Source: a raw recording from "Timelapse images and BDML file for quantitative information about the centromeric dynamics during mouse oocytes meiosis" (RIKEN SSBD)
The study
The authors examine the SUMO pathway at centromeres during meiosis in mouse oocytes.

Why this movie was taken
It is one of four stage positions, one live oocyte each, from one confocal session with SUMO2ga, a SUMO2 mutant that cannot be conjugated to proteins. The collection has no conjugatable SUMO2 recording for comparison. Left: merge of chromatin (magenta, probably H2B-mCherry) and SUMO2ga (dim green, probably mNeonGreen); right: SUMO2ga alone in grey. Labels are inferred; there is no kinetochore marker. The field is 30 x 30 µm, smaller than the cell (0.0853 µm per pixel). There are 15 frames over 131.7 min, 9.6 min apart except the last step (7.0 min). Time 0 is the first frame; time since meiotic resumption was induced is unknown and no stimulus is recorded. By appearance, it starts at the germinal-vesicle stage and covers only early meiosis I. Each frame is a smoothed maximum projection of 10 planes 2.7 µm apart, so depth is lost. Contrast is fixed, but the SUMO2ga display exaggerates brightness differences; fine mottling is probably noise. There is no bleach correction or registration; whole-field jumps are probably microscope re-centring.

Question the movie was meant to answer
Where is non-conjugatable SUMO2 relative to the chromatin, and does its distribution change over the recording?

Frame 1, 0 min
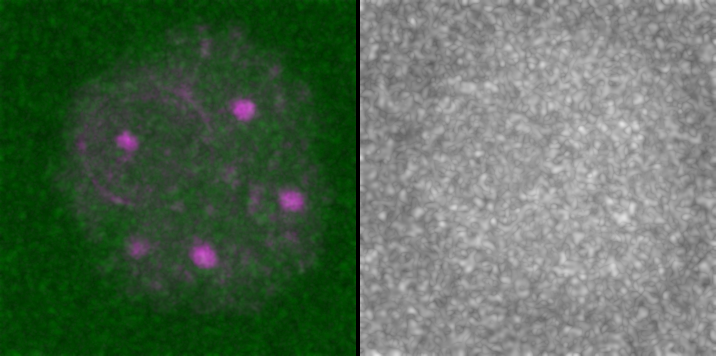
This is a fully grown mouse oocyte, apparently still arrested in prophase I: its chromatin lies within a rounded nucleus, the germinal vesicle, about 22 µm across. The brightest histone-labelled foci, about five and each roughly 2 µm wide, are probably chromocentres, where pericentromeric heterochromatin from several chromosomes clusters. The remaining chromatin is faint and dispersed. A thin, incomplete chromatin arc about 11 µm across probably borders the nucleolus, with one focus projected inside it. No individual condensed bivalents are visible. On meiotic resumption, oocytes normally condense their chromosomes, dismantle the nuclear envelope and build a spindle.

SUMO2 is normally joined through its C-terminal glycine to lysines on target proteins by an E1, the E2 Ubc9 and often E3 ligases, and SUMO proteases remove it. SUMO2ga, probably a glycine-to-alanine change, cannot form that bond, so it tests where SUMO2 goes without conjugation, although it might still bind SUMO-interacting motifs. Endogenous SUMO should still function in this cell.

At this point SUMO2ga is diffuse, slightly stronger over the nuclear region than in the surrounding cytoplasm, and not concentrated at the chromocentres. Inside the perinucleolar arc it is a little weaker than elsewhere in the nucleus, as if the dense nucleolus partly excludes it. That suggests a largely soluble pool that mildly favours the nucleoplasm. What remains to be seen is whether this distribution survives nuclear breakdown.

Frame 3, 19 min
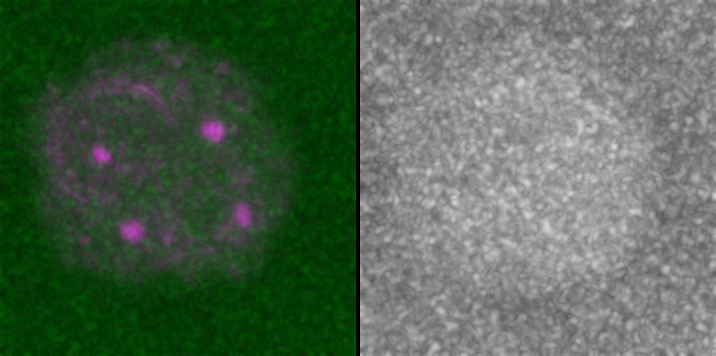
The oocyte still has an intact germinal vesicle: the chromatin domain keeps its rounded outline at about 22 µm, the perinucleolar chromatin arc persists, and no individual bivalents have condensed. Any commitment to meiotic resumption is therefore not yet visible in the chromatin.

The chromocentres do not simply shift with the nucleus. Their projected spacing changes, and only four are prominent instead of five, with the clearest rearrangement among the lower foci after 9 min. Nuclear rotation or chromatin movement, probably driven by cytoskeletal forces, could explain this. Two foci may have merged or overlapped, or one may have fallen between the widely spaced planes, so fusion is not established.

SUMO2ga remains diffuse, and its modest nuclear preference is now easier to see against the surrounding cytoplasm. It still shows no enrichment at chromocentres or along the arc, and it stays weaker inside the arc, where about a third of the nuclear excess is missing even though nucleoplasm above and below contributes to the projection. This fits a mostly soluble pool held unequally across an intact envelope and partly kept out of the nucleolus, although a small chromatin-bound fraction could be hidden in this signal.

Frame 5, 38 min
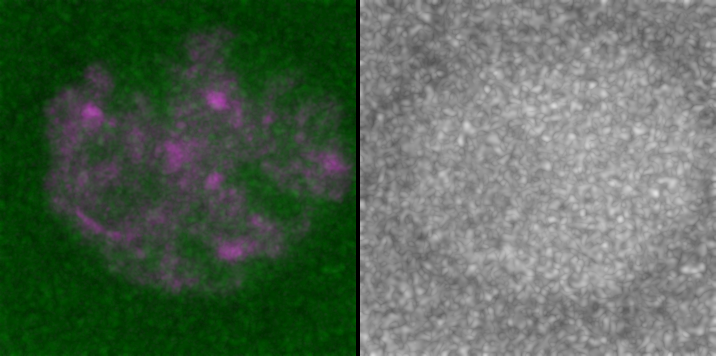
The oocyte is now reorganising its chromatin inside a nucleus that is probably still closed. At 28 min the dispersed chromatin filled the nucleus evenly, with four prominent chromocentres; within the next frame interval it drew into lobes split by deep clefts, spanning about 25 µm, with about six foci and coarser clumps. No separate bivalents are visible, so condensation is incomplete. Foci may have split, moved or come into a sampled plane. In other oocytes, rising CDK1 activity drives condensation before the envelope opens, so meiotic resumption is probably under way. A short arc remains at one edge, probably the border of the nucleolus.

The clefts divide the chromatin more than the nucleus. SUMO2ga still fills one compact region about 22 µm across, as large as at 28 min and only somewhat longer than wide, and it is as strong in the clefts as over the chromatin. Its excess over the cytoplasm has not fallen, as would be expected soon after rupture for a soluble protein this small, so the barrier is probably intact. SUMO2ga is still weaker inside the arc, suggesting that the nucleolus persists, and it does not mark the foci. The pool therefore occupies the nuclear space without following the chromatin; no envelope marker confirms this.

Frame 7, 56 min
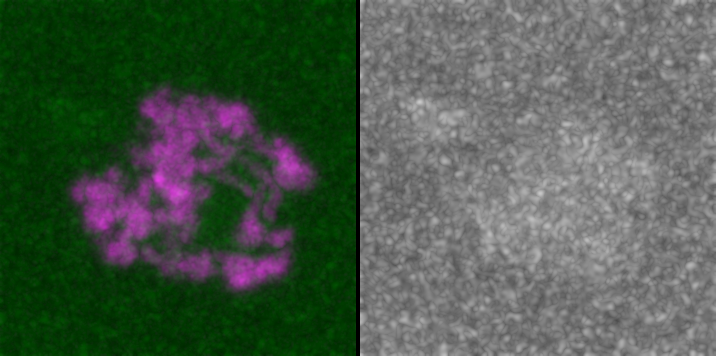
The oocyte now probably breaks down its germinal vesicle, between 47 and 56 min. At 47 min SUMO2ga still filled a well-bounded nuclear region, now indented on one side, and stood out more strongly than at 38 min, so the envelope was probably deformed but still a working barrier. By 56 min roughly 60% of that excess is gone, leaving a faint haze around the chromatin, as expected if a soluble pool mixes with cytoplasm once the barrier fails.

Chromatin condenses and draws inward, from about 24 µm across at 47 min to roughly 20 by 17 µm, forming bright clumps joined by thread-like strands. Separate bivalents remain unresolved. A chromatin-poor gap shrinks from about 9 to 5 µm. This gap is probably nucleoplasm vacated by condensing chromatin, not the nucleolar site: at 47 min it holds some of the strongest SUMO2ga, and the nucleolar arc lay on the opposite side at 38 min. Both the arc and the weaker SUMO2ga inside it are gone by 47 min, so the nucleolus has probably dispersed just before the envelope opens. In other oocytes, actin and microtubules help gather chromosomes after breakdown; neither is labelled here.

SUMO2ga does not follow the condensed chromatin. A patch about 3 µm long lies outside it at both times, at the mouth of the nuclear indentation at 47 min. In other mouse oocytes, microtubule-organising centres are stretched along the envelope and sit in invaginations before breakdown (PMC4501430), so the patch might be one; nothing here identifies it.

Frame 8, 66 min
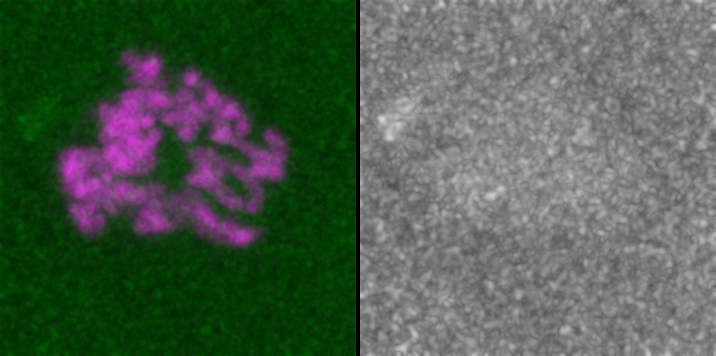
The oocyte is turning its tangled chromatin into chromosomes. Between 56 and 66 min the thread-like strands thicken into smoother rods and rounded lobes, many about 2 µm wide, and gaps open between them, most clearly on one side. One open loop there could be a bivalent held by chiasmata, or simply overlapping arms. Condensin-driven compaction under CDK1 is the likely cause, as in other oocytes. The other side stays a dense clump, so bivalents cannot be counted.

Gathering slows: the mass shrinks only slightly, to about 19 by 16 µm, while the chromatin-poor gap narrows to about 3 by 5 µm. No metaphase plate is forming yet.

SUMO2ga keeps a faint, broad haze around the chromosomes, neither brightening on the rods nor sharply bounded. A freely mixing pool should have evened out by now, so the leftover may reflect fewer organelles in the former nuclear region, weak binding there, or membrane remnants. The unidentified patch outside the chromatin persists.

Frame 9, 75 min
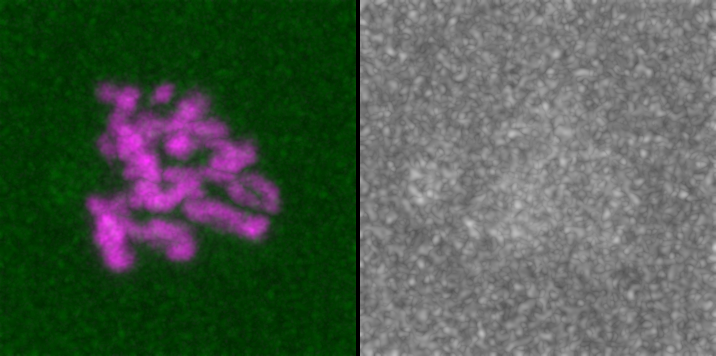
The oocyte is resolving its tangle into individual chromosomes. Between 66 and 75 min the dense clump opens into smooth rods about 2 µm wide, several now traceable for 5 to 7 µm, with clear cytoplasm between them. A rod and neighbouring loop seen at 66 min probably persist: the rod is straighter and better defined, and the loop is narrower. That suits a bivalent whose homologues stay joined at chiasmata while condensin compacts their arms. Overlap still prevents a count toward the expected 20.

Chromosomes also keep gathering, mainly along one axis, from about 19 by 16 to 16 by 16 µm, and the former chromatin-poor gap is broken up by chromosomes. Early microtubules probably contribute, but no plate has formed.

SUMO2ga retains its faint perichromosomal haze, without outlining the rods, so compaction does not reveal chromosome binding. What is probably the same unidentified patch is more diffuse and now lies closer to the chromosomes, perhaps drawn inward with them; its identity remains open.

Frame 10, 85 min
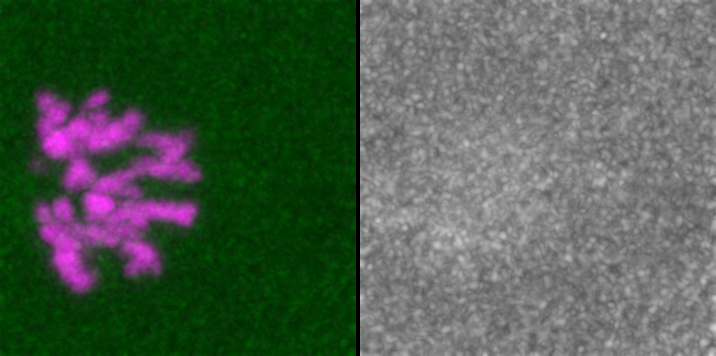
The oocyte's chromosomes are separating into distinct bodies while the group changes shape: it narrows from about 16 to 14 µm along one axis and lengthens slightly, to about 17 µm, along the other, so it is rearranging more than gathering evenly. On one flank, several smooth arms now point outward nearly in parallel, including a straight rod about 6 to 7 µm long. Relative to the rods at the lower end, this flank has moved inward, so the change is more than a shift of the whole field. Early microtubules, pushing on arms through chromokinesins as in other oocytes, could produce this arrangement, as could actin-driven gathering; chance overlap remains possible. The loop seen at 75 min is no longer clearly closed, perhaps because it turned, so its identity as a bivalent stays uncertain. No plate has formed.

SUMO2ga's faint haze stays centred on the chromosomes without outlining them, which fits a regional cytoplasmic difference or weak local retention. The group now lies close to the edge of the field, so the cytoplasm that held the separate patch is mostly out of view. A faint SUMO2ga brightening remains at that edge; the patch may be there, or may have merged with the haze, so its disappearance cannot be claimed.

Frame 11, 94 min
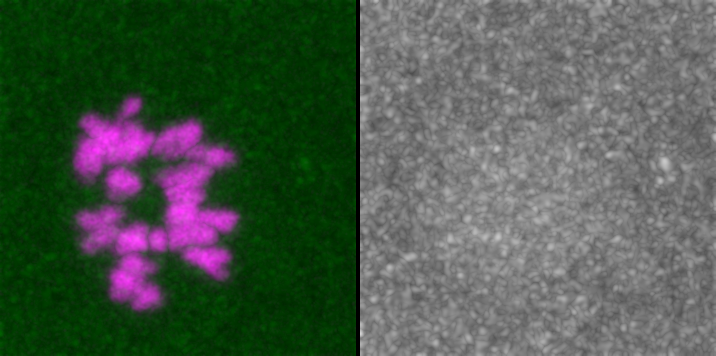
The oocyte's chromosomes are now arranging around a clear centre. The tangled middle seen at 85 min has opened into a chromosome-free space about 2-3 by 5 µm, bordered by short, thick bodies in an irregular ring, while the group stays close to its earlier size, about 14 by 18 µm. In other mouse oocytes, microtubules assembling after nuclear breakdown push chromosomes to the surface of the young spindle, forming a prometaphase belt. This may be an early stage of that, though without a spindle marker, and with depth projected away, chance overlap could also make a ring.

The long parallel arms are gone; projections are mostly 2-4 µm. Further condensin-driven shortening probably contributes, but so fast a change also suggests bivalents tilting into depth.

SUMO2ga remains a faint regional haze, marking neither the chromosomes nor the open centre distinctly. A small SUMO2ga focus appears 5-6 µm outside the chromosomes; whether it is the earlier patch, an aggregate or a vesicle is unknown.

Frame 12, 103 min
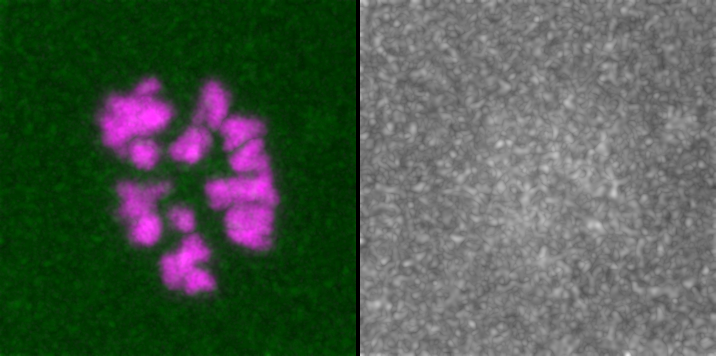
The oocyte's chromosomes are spreading around the open centre and pulling apart into compact bodies. The continuous column that formed one flank at 94 min is now several thick blocks, and that flank has moved outward relative to the opposite side. The group widens from about 14 to 15 µm while staying about 18 µm long, and its interior gap broadens to roughly 3-5 µm, with one small body inside. The ring persisting and opening makes chance overlap less likely. A growing microtubule mass pushing chromosomes outward, as in the mouse prometaphase belt, is the probable cause.

Outward-projecting arms on this flank have given way to a smooth outer edge with a bar about 5-6 µm long pointing inward, so bivalents are probably reorienting. About ten bodies or groups are distinguishable, fewer than 20, so some still overlap.

SUMO2ga keeps its faint haze around and between the chromosomes, with no consistent enrichment on them. The outlying focus is now only a weak, diffuse patch, arguing against a stable structure, although it may have left the sampled planes.

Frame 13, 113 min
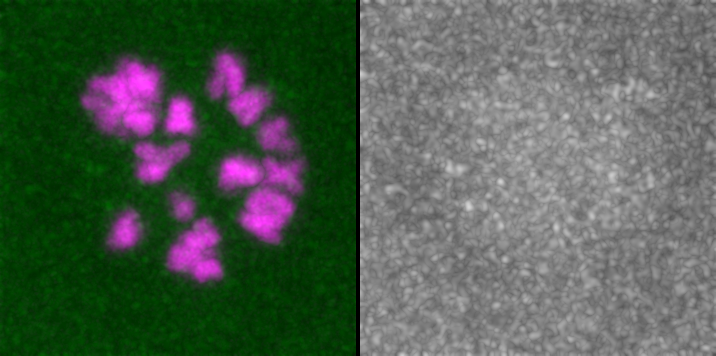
The oocyte's chromosomes are now spreading quickly. The group widens from about 15 to 19 µm and lengthens from 18 to 20 µm, as opposite flanks move apart and gaps open between neighbours. The chromosome-free centre reaches about 5-6 µm, still with one small body inside. This strengthens the case for a growing microtubule mass pushing chromosomes outward, with kinesins on their arms probably contributing, as in other mouse oocytes.

About 12 bodies or groups are distinguishable. The inward-pointing bar seen at 103 min has separated into a bright inner body and a fainter outer one, so it was probably two overlapping bivalents rather than one reorienting. A body now lies alone on the opposite flank; it probably left a neighbouring group, but it could have entered from another depth. One peripheral body shows two parallel arms, consistent with a compacted bivalent.

SUMO2ga's haze broadens with the group but does not thin out as it spreads, so the total excess in this region has grown since 75 min. A fixed remnant of the nuclear pool would have become fainter. More likely SUMO2ga fills a growing spindle region that excludes organelles, or finds new weak binding there. A weak patch again lies just outside one flank, its identity still unknown.

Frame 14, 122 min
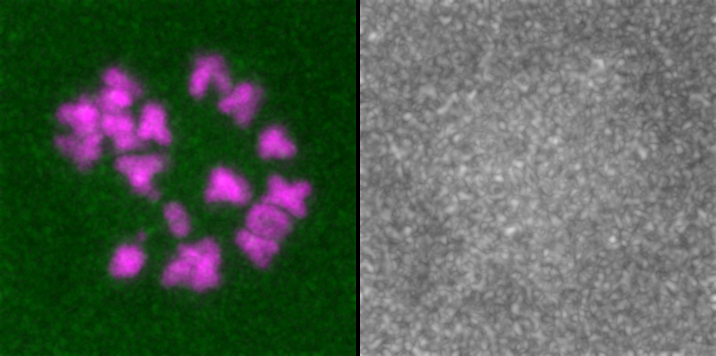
The oocyte's chromosomes are still spreading, but now mainly along one axis: the group widens from about 19 to 22 µm while staying about 20 µm long. The dense clump on one flank opens into several bodies, and the chromosome-free space between the upper flanks grows from about 5 to 7-8 µm. A growing microtubule mass pushing on chromosome arms remains the probable cause. No metaphase plate has formed.

Individual bivalents are becoming recognisable, with about 15 bodies or groups of the expected 20. The peripheral body with two parallel arms has opened into a V, and others look triangular, cross-like or ring-shaped, as expected for homologues joined by chiasmata. The inner body has separated further from the opposite flank. A thin tail and a tiny chromatin dot appear beside two bodies; they could be arm tips or stretched ends, or pieces lying at another depth.

SUMO2ga's weak haze covers the chromosomes and open centre alike, and no bivalent stands out by eye. Averaged over all bodies, the signal is very slightly higher on chromosomes than between them, a small part of the regional excess. Weak binding could produce that, but so could histone signal leaking into the SUMO2ga channel, so individualisation reveals no clear chromosome binding.

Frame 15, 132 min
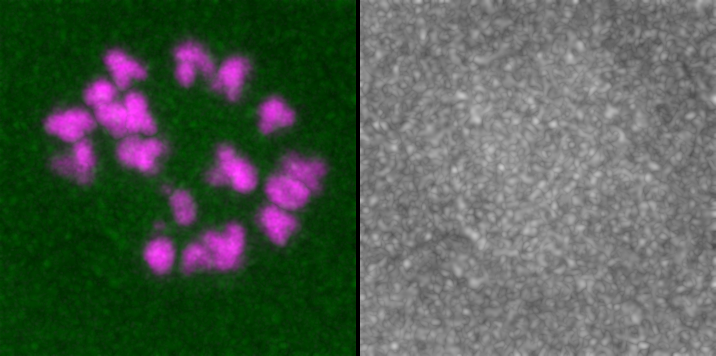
The oocyte is still in early prometaphase: its chromosome ring widens from about 22 to 24 µm while staying about 20 µm long, and no metaphase plate has formed. The peripheral bivalents also advance the same way around the open centre, by roughly 10°, keeping their order. Re-centring alone cannot produce that, so the young spindle, or the whole oocyte, probably turned.

The dense flank loosens further, leaving about 17 bodies or groups distinguishable. The inner body now shows a bright rod with a fainter lobe, so a bivalent has tilted or two overlap. One tiny chromatin dot stays with its rounded neighbour, while the former tail has become a dot beside another body. Their persistence suggests real chromatin, perhaps thin chromosome ends.

SUMO2ga remains a regional haze that fills the ring, with at most a very slight average excess on the chromosomes that signal leakage could explain. Over the recording it lost its nuclear excess at envelope breakdown, then partly rebuilt: the haze has about doubled in total since 66-75 min as the ring opened. That suits a largely soluble pool concentrating in an organelle-poor spindle region, but weak binding or small centromeric pools could be missed, and without conjugatable SUMO2 the contribution of conjugation is untested.

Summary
This mouse oocyte leaves prophase arrest by condensing its chromosomes, opening its nucleus and starting to arrange bivalents for meiosis I. From 0 to 28 min the germinal vesicle stays rounded, with SUMO2ga slightly enriched in the nucleoplasm and weaker over the nucleolus. At 38 min the chromatin splits into lobes, but SUMO2ga still fills one compact nuclear region. By 47 min the nucleus is indented and the nucleolus has probably dispersed, yet the SUMO2ga excess is at its highest, so the barrier probably fails between 47 and 56 min, when about 60% of that excess disappears. Chromatin meanwhile condenses into clumps and strands, draws inward, and resolves into rods by 75 min, as expected from CDK1-driven condensin activity.

The gathering then reverses. A chromosome-free centre opens at 94 min, and the group widens from about 14 to 24 µm by 132 min, probably because a growing microtubule mass pushes chromosomes outward into an early prometaphase belt. In other mouse oocytes the early spindle is an apolar sphere with chromosomes moving over its surface (PMC12457643). About 17 bodies or groups become distinguishable out of an expected 20. No metaphase plate or anaphase occurs. Microtubules, envelope and kinetochores are unlabelled, so those mechanisms are inferred.

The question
The movie answers this partly. Non-conjugatable SUMO2 is diffuse, with mild nuclear enrichment and partial exclusion from the nucleolus before breakdown, and loses most of its excess by 56 min. It does not become uniform: a weak haze surrounds the chromosomes and fills the spaces between them, and from about 103 min it expands with the chromosome ring, roughly doubling in total between 66-75 and 132 min. Sister oocytes also lose their excess at breakdown and partly or fully rebuild it around the chromosomes. No chromocentre, rod or bivalent is visibly marked. Averaging shows a very slight excess on chromosomes late in this oocyte, small beside the regional haze and absent in one sister, so weak binding cannot be separated from leakage of histone signal. Fixed-cell staining elsewhere places endogenous SUMO-2/3 on chromosomes after breakdown (PMC11496499), a pattern SUMO2ga does not show here. Weak signal, wide plane spacing and the missing kinetochore marker could hide a small centromeric fraction, and without a conjugatable SUMO2 recording the need for conjugation is untested.

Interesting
1. SUMO2ga's nuclear excess rises just before breakdown, while the nucleus becomes indented and the nucleolus disappears. Two sister oocytes show the same late rise. Nuclear import, or space freed by the dispersing nucleolus, could explain it. The rise is clear but its cause is not; image lamin, a nucleolar marker and an inert nuclear reporter together, and block import.

2. SUMO2ga's haze does not even out after breakdown but grows with the chromosome ring. Soluble proteins, including an inert GFP tetramer, concentrate in the nuclear volume at breakdown in C. elegans oocytes, where ER sheets around the later spindle exclude organelles (PMC11222656). That is a likely explanation, with binding through SUMO-interacting motifs as the alternative. Confidence in the growth is good; compare an inert fluorescent protein and a SUMO2ga mutant unable to bind those motifs, and use photobleaching to measure mobility.

3. Chromosomes gather until about 85–94 min, then spread around an open centre, and the ring turns roughly 10° between 122 and 132 min. Gathering forces may give way to outward microtubule pushing. The reversal is clear, but the turn could be whole-oocyte rotation; label microtubules and the cortex, and add nocodazole or inhibit chromokinesins.

